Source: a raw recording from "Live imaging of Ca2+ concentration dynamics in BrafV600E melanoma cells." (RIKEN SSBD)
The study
The authors ask what triggers Ca2+ transients in mouse tumour cells, used as a proxy for prostaglandin E2 secretion, using intravital imaging, cultured cells and whole-mouse bioluminescence.

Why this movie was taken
It is one of a set of 3-minute recordings of parental or Tbxa2r-knockout (no thromboxane A2 receptor) melanoma cells, taken in sequence in six dishes as medium and then receptor agonists were added. Here: parental BrafV600E mouse melanoma cells, serum-starved, wide-field, 40x. The step is probably 100 nM U46619, a thromboxane A2 receptor agonist; the drug is inferred from the file name ("U44619"), while the archive lists I-BOP. Addition time is not recorded (inferred: around the start). Inferred earlier steps in this dish: medium (15 min before), 10 nM I-BOP (12 min), 100 nM I-BOP (8 min); no washout recorded. Left: GCaMP6s, grey, brighter when cytosolic Ca2+ rises; fixed contrast, gamma 0.7. Right: dF/F of the same field, black (0) through red and yellow to white (1 or more); F is each pixel's 20th percentile over the movie, and field-wide changes were subtracted. Movement and focus shifts also show in dF/F; a rise lasting the whole movie does not. 19 frames, about 10 s apart (4 s exposure), 0 to 180 s; 0.568 µm per pixel; binned 5 x 5, lightly smoothed.

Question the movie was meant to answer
Does cytosolic Ca2+ in parental melanoma cells change during this agonist step, and if so, when and in which cells?

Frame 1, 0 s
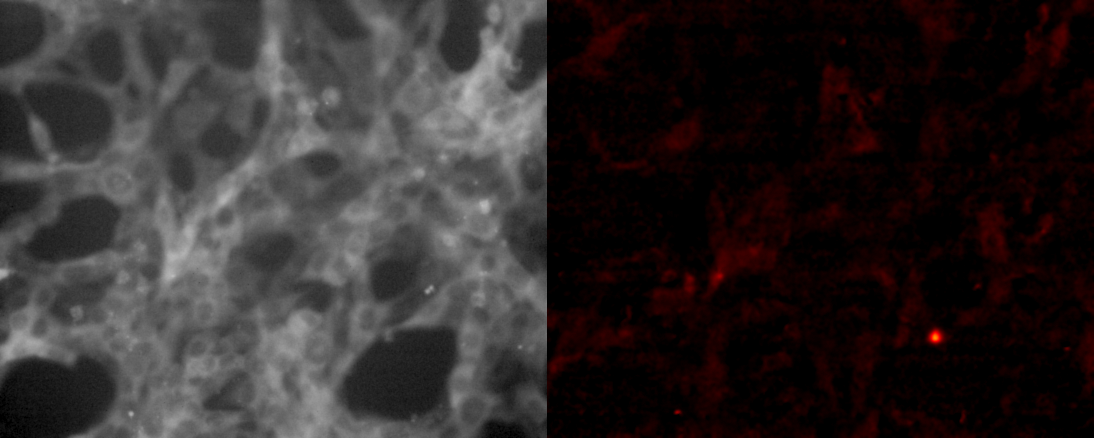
These BrafV600E melanoma cells form a crowded, partly overlapping network of spread bodies and processes around cell-free gaps, and GCaMP6s in their cytosol reports free Ca2+. In other cells, the thromboxane A2 receptor couples mainly to Gq: phospholipase C makes IP3, the ER releases Ca2+, and store-operated entry can sustain the rise before pumps clear it. High Ca2+ can activate cytosolic phospholipase A2, freeing arachidonic acid for prostaglandin E2 synthesis, which is why Ca2+ serves here as a proxy for secretion.

The step asks whether U46619, if that is the drug, can still trigger this pathway. The cells have probably already met I-BOP twice, so their receptors may be occupied or desensitised, as U46619 itself does to human thromboxane receptors in HEK cells (PMC2680961), and a weak response would not show that the receptor is absent.

At the start most cells are close to their own low baseline, with only faint, patchy dF/F over some cell bodies. One round spot, about 6 µm across, stands out at the rim of the large gap, and GCaMP6s itself shows a small bright body there. It is smaller than a cell body, so it may be Ca2+ confined to a process or bleb, or a bright particle that later moves away. Because any elevation lasting the whole recording disappears from dF/F, quiet cells are not necessarily at rest.

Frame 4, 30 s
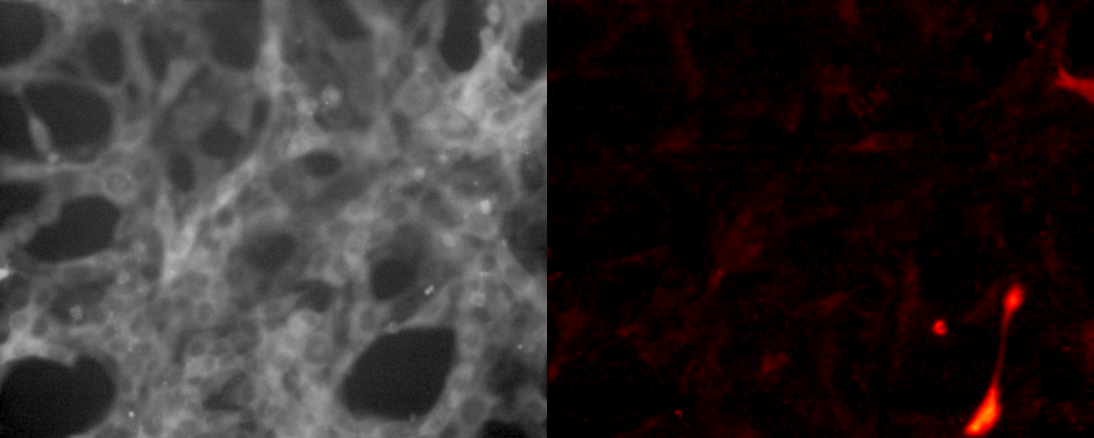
A few cells have raised their cytosolic Ca2+ while most of their neighbours stay near baseline, so the response so far is sparse and staggered. A cell at the margin of the field, beside the dense cluster, was up by 10 s and is still elevated, though lower, at 30 s. Next to the large gap, a slender shape switched on between 20 and 30 s, and GCaMP6s reports the rise along about 80 µm, from a large body through a thin process to a swelling at its far end. This could be one long cell, or two cells touching through a process.

In other cells, IP3-driven ER release regenerates as a wave at tens of µm per second, which could fill one such cell between two frames and hide where it began; if there are two cells, they either share a trigger or signal to each other within 10 s. The elevation in the margin cell may need repeated release or Ca2+ entry. Agonist acting on cells with different thresholds could explain the stagger, but so could spontaneous activity.

The small spot has shifted about 6 µm along the gap rim, which favours a moving bleb or particle over a Ca2+ signal.

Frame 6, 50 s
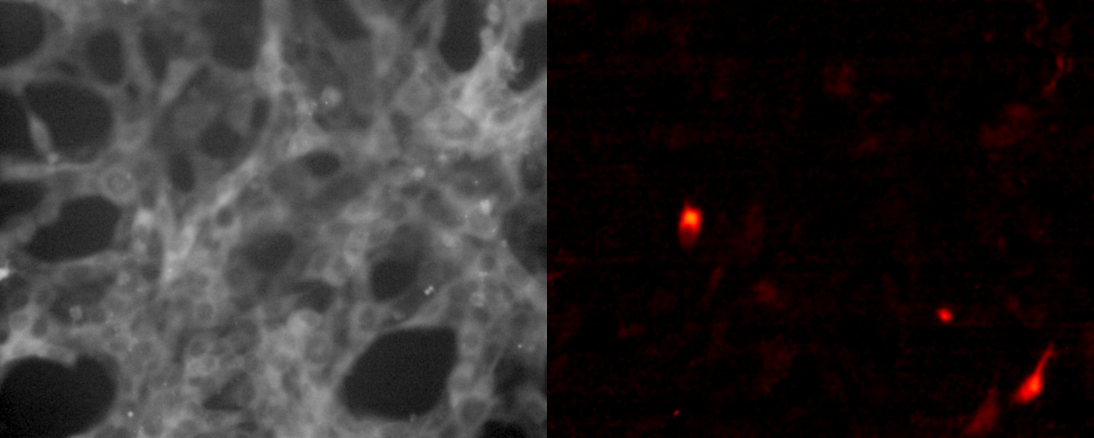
Ca2+ signalling remains a sequence of transients in single cells or small groups rather than a shared rise. The margin cell is back near baseline by 40 s. The slender shape is still high at 40 s, with its thin process brighter than at 30 s, but by 50 s the process and far swelling have gone quiet and only a faint elevation remains in the large body. Ca2+ was cleared mostly within 10 s, probably by SERCA and plasma-membrane pumps. A thin process may empty faster because it has more membrane per volume, but the bulky far swelling emptied too, so that end may belong to a separate cell with its own time course.

Two other cells are now up. One lies about 30 µm from the large body, and its rise between 40 and 50 s, as its neighbour fell, could reflect ATP, a prostanoid or gap-junction coupling, though coincidence is possible. The other, about 200 µm away, was barely elevated at 40 s and is now strong, mainly at one end. That distance suggests independent firing, not one spreading wave.

The small spot keeps drifting, further supporting a moving particle or bleb.

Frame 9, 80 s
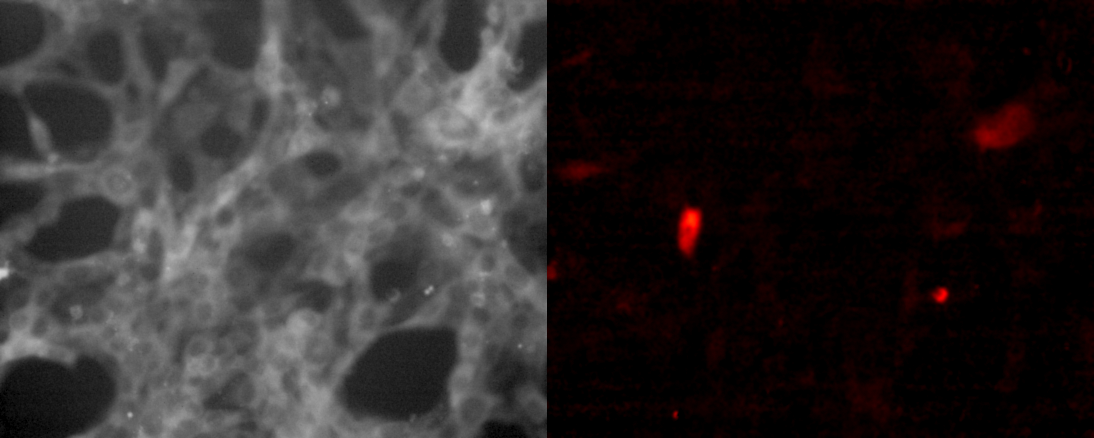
The responding cells now differ in how long they hold Ca2+ up, and still only a few respond. The cell beside the slender shape stays high at 60 s and is near baseline by 70 s, a short transient cleared within about one frame. No adjacent cell takes over as it falls, so a continuing relay gains no support. The distant cell remains elevated through 80 s. At its brighter end, Ca2+ dips at 60 s and rises again at 70 s, which points to repeated release or renewed entry rather than one slow decay. Its other end climbs steadily until 70 s, so the body is now more evenly lit. Ca2+ spreading through the cytosol could contribute, but the ends follow different time courses, so separate release sites or a second, overlapping cell may be involved.

A cell in the dense cluster climbs gradually from 50 to 80 s, without an abrupt onset. Slow store-operated entry could do this, but so could movement or focus drift; light from overlapping cells may also dilute its dF/F.

The small spot has travelled about 10 µm since 50 s, more like a moving particle or bleb than Ca2+ signalling.

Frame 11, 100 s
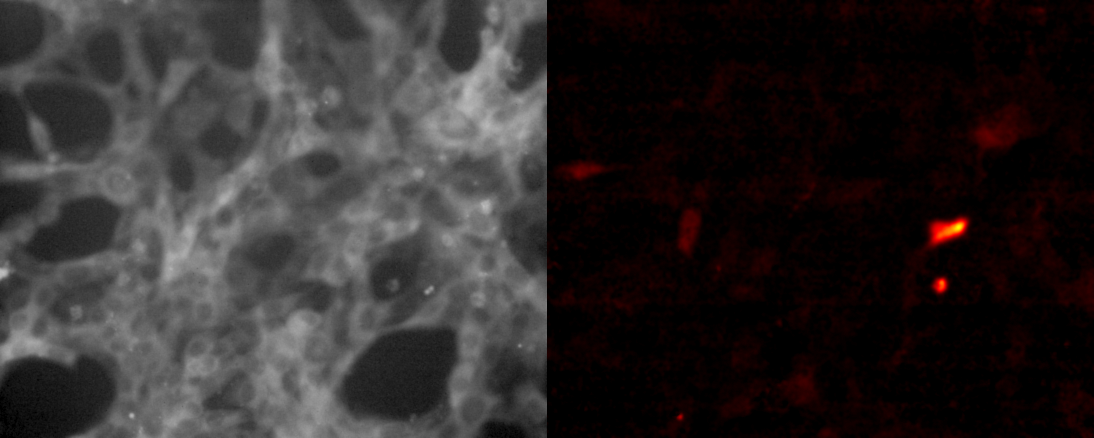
Another cell has now entered the sequence while two earlier responders recover, so Ca2+ activity still moves among scattered individuals. The new responder, near the smaller gap and roughly 60 µm from the dense-cluster cell, is faintly elevated at 80 s, clearly up at 90 s and the strongest cell by 100 s, highest toward one end. A slow build followed by a steeper rise fits Ca2+ priming IP3 receptors for regenerative release, though accelerating entry could look similar. Its late start, with no active cell between it and the cluster, suggests its own threshold or spontaneous timing.

The distant cell declines through both intervals and is only faint by 100 s. GCaMP6s generally reports falls within seconds, so this slow decay probably reflects continuing influx or release against the pumps. The cluster cell also fades without visibly moving, which makes a real Ca2+ transient more likely than drift.

The small round spot shifts another 5 µm or so, again like a moving bleb or particle.

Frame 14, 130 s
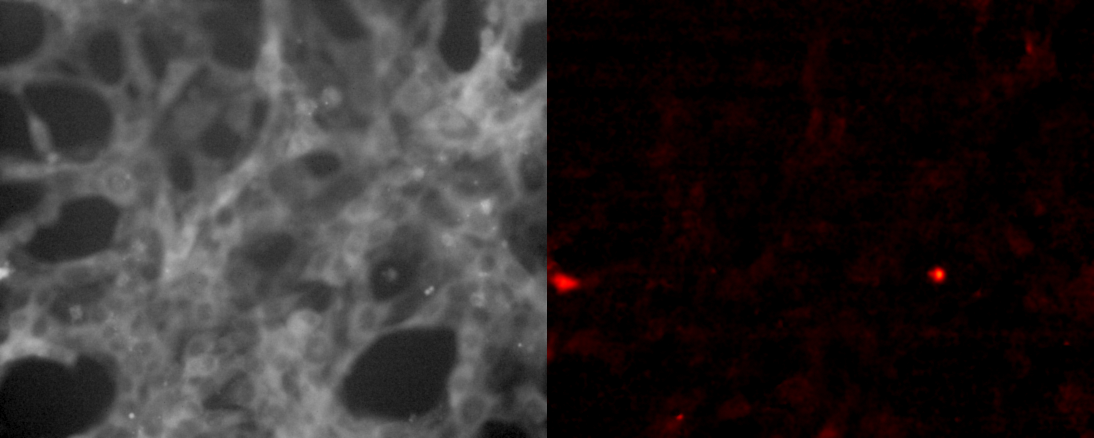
Individual cells keep firing Ca2+ transients out of step, with one clearing and another starting far away. The cell near the smaller gap stays high at 110 s, only slightly below its 100 s level, then loses most of its signal by 120 s and is at baseline by 130 s. A held peak followed by a steep fall suggests release or entry shut off and pumps took over. Its Ca2+ fell along the whole body while staying higher at the same end until 110 s, so local sources or overlapping cells may shape that gradient.

The faint cluster and distant cells also return to near baseline. A cell at the opposite field margin, about 200 µm from the fading one, switches on between 110 and 120 s and remains up at 130 s. With no chain of active cells between them, independent firing remains likelier than a wave, whether agonist-driven or spontaneous.

The small spot matches a ring-like body that moves about 6 µm, which strengthens the particle or bleb reading.

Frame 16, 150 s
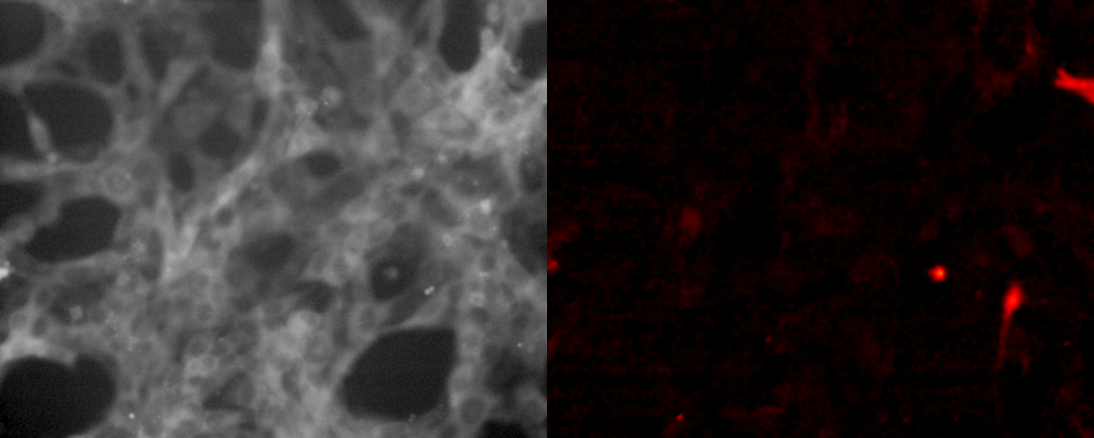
Two cells that fired early in the recording are firing again, so individual cells can repeat a Ca2+ transient after more than 90 s of quiet. The fork-ended cell at the field margin beside the dense cluster, high at 10–30 s, rises faintly by 140 s and strongly by 150 s, with the same outline and the same peak dF/F. The far swelling of the slender shape by the large gap, high at 30–40 s, switches on again between 140 and 150 s, strongest in the swelling and weaker along its process. The large body that rose with it before stays quiet this time, so the swelling is most likely the body of a separate cell.

Refilled ER stores and recovered IP3 receptors would permit such repeats. In other cell types, IP3-driven spikes recur at random intervals, and modelling adds a fixed recovery time (PMC2917103), so a repeat fits either spontaneous firing or weak, lingering receptor stimulation. No active cells link these two, about 130 µm apart, so a relay gains no support, although they also fired close in time before.

The active cell at the opposite margin lost nearly all its signal between 130 and 140 s, so its pumps overtook release and entry within about one frame. The round particle or bleb has stopped drifting inside the smaller gap; its steady dF/F probably reflects its arrival at a formerly dim place.

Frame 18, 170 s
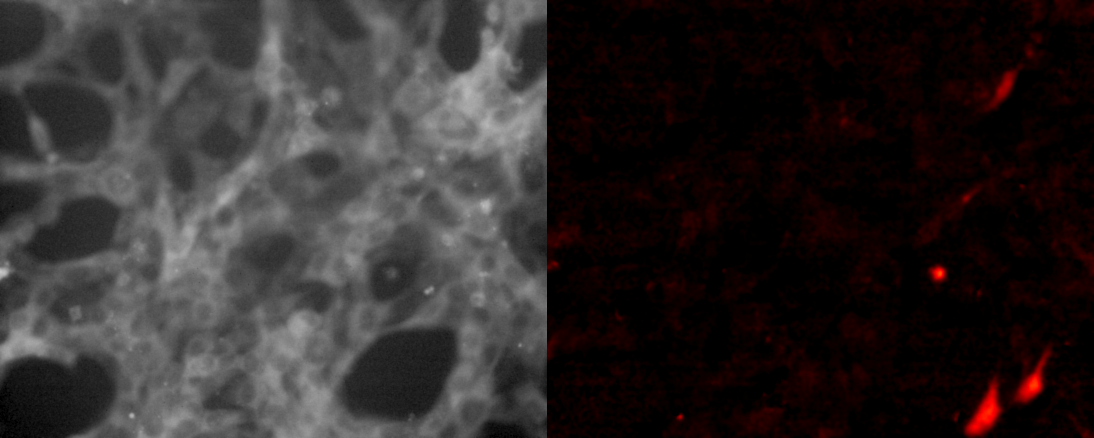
The cells beside the large gap are going through a second round of Ca2+ transients, now in a different order. The slender cell, whose body was the far swelling at 30 s, stays high at 160 s as its process brightens away from the body, lagging it as slow spread or release along a thin process would, and as it did between 30 and 40 s. By 170 s body and process are both quiet. Two cells near the far end of that process take over, and both have fired before: the one active at 50–60 s is moderately up at 160 s and strong by 170 s, while the large body active at 30–40 s, about 30 µm from it, switches on between those times.

In the first round the large body rose together with the slender cell; now it follows about 20 s later. These cells and the forked one repeat after roughly 110–140 s. Released ATP, a prostanoid or gap junctions could bring neighbours close to threshold together, but similar recovery times alone could also realign them, and the changed order argues against a fixed relay.

The forked cell is still up at 160 s and off by 170 s, while a cell about 40 µm away goes from faint to clear; that neighbour had not followed the forked cell's first transient. A fainter elongated cell rises separately, and most of the field remains near baseline, so there is no field-wide agonist response.

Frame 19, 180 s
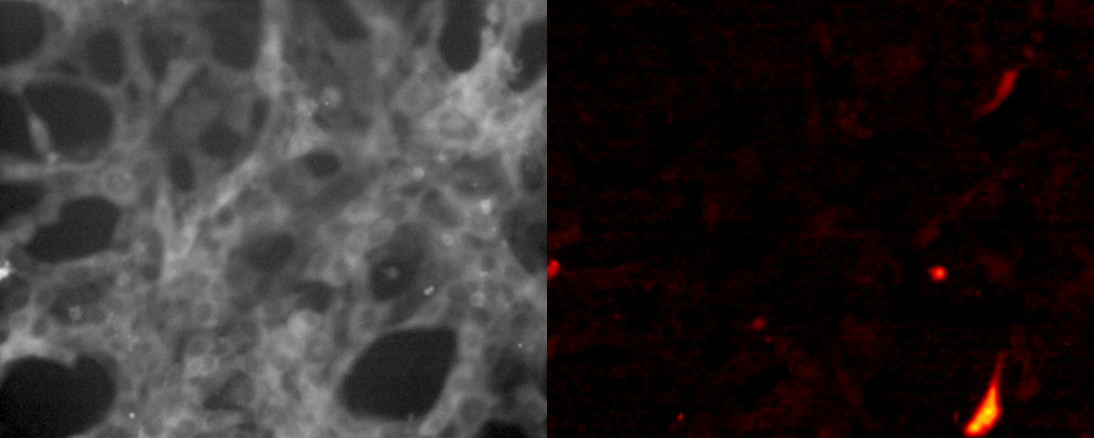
Two neighbouring cells that were both high at 170 s now part ways, so each controls its own Ca2+ even if they shared a trigger. One drops almost to baseline within a frame, its pumps outpacing release and entry. The other, the large body by the gap, climbs to a stronger dF/F, matching its first peak at 40 s, and its process now lights up about 13 µm farther from the body, either because Ca2+ spreads along it or because a weaker signal there has become detectable. This argues against gap junctions freely equalising Ca2+, but IP3 passage or released ATP could still have started both.

The cell near the former forked responder holds its level, and the faint elongated cell drops by about half. At the opposite field margin a small patch becomes clearly elevated, close to the cell that fired at 120–130 s but outside its outline, so probably another cell, only partly in view, is just starting.

Over three minutes, a few scattered cells fired, mostly out of step, with no evident shared onset, and four of them fired twice. Spontaneous activity or weak, desensitised receptor signalling fits; attributing it to agonist needs the medium and knockout recordings.

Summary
These melanoma cells raise cytosolic Ca2+ singly or in small groups, in short transients reported by GCaMP6s. In other cells, thromboxane A2 receptors act through Gq, phospholipase C and IP3 to release ER Ca2+; entry can prolong the rise and pumps end it. The movie shows Ca2+ only, not this pathway or prostaglandin secretion.

Eight cells fired clearly, giving twelve transients, and a few more rose faintly, while most stayed near baseline. A forked margin cell was up at 10–30 s. By the large gap, a slender cell and a large body touching its process rose together by 30 s, and a neighbour followed at 50–60 s. A distant cell was up from 50 to about 90 s, a cell near the smaller gap peaked around 100 s, and one at the opposite margin was up at 120–130 s. Then the first four fired again: the forked and slender cells at 150–160 s, the neighbour at 160–170 s and the large body at 170–180 s. A cell near the forked one also rose at 170–180 s. Transients lasted about 10–40 s. Onsets showed no travelling front.

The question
The movie answers partly. Cytosolic Ca2+ does change, in scattered parental cells throughout the recording, against a mostly quiet field at 0 s. The small round spot is a moving particle or bleb, drifting about 36 µm from one gap into another, and should not be counted.

It does not show that agonist caused these changes. No shared onset marks an addition, whose time is unknown. By the same count, the medium recording of this very field 15 min earlier held only two transients, so activity is higher here. But one of those two was in the cell near the smaller gap, which therefore also fires without agonist, and knockout cells in medium gave eight, mostly weaker. Other parental dishes gave three before any addition and one in 10 nM I-BOP. Rates vary this much between dishes, so one field per condition cannot settle it. Earlier I-BOP may have desensitised receptors, and dF/F hides sustained or uniform rises.

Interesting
1. Four cells fire twice, 110–140 s apart, with the same outlines and similar peaks. Refilled stores and recovered IP3 receptors could set this interval. Sure of the repeats; two events per cell cannot show a rhythm. Test with longer recordings and store-refilling block.

2. Gap-side neighbours fire close in time in both rounds, but in a different order: the large body rises with the slender cell first, then about 20 s after it. Local ATP, prostanoids or gap junctions could favour this, but similar recovery times could too, and less overlap beside gaps may make signals easier to detect. Low confidence in coupling; compare with shuffled timings, then use apyrase, a COX inhibitor or gap-junction block.

3. Cells differ in how long Ca2+ stays high: one beside the gap lasted under 30 s, the distant one about 40 s, with a dip and second rise. Longer or higher transients might activate phospholipase A2 more; in MDCK cells only about one in ten transients released detectable prostaglandin E2, above a Ca2+ threshold (PMC10945702). Fairly sure of the difference, not its cause; test with faster imaging, Ca2+-free medium and a prostaglandin E2 assay.

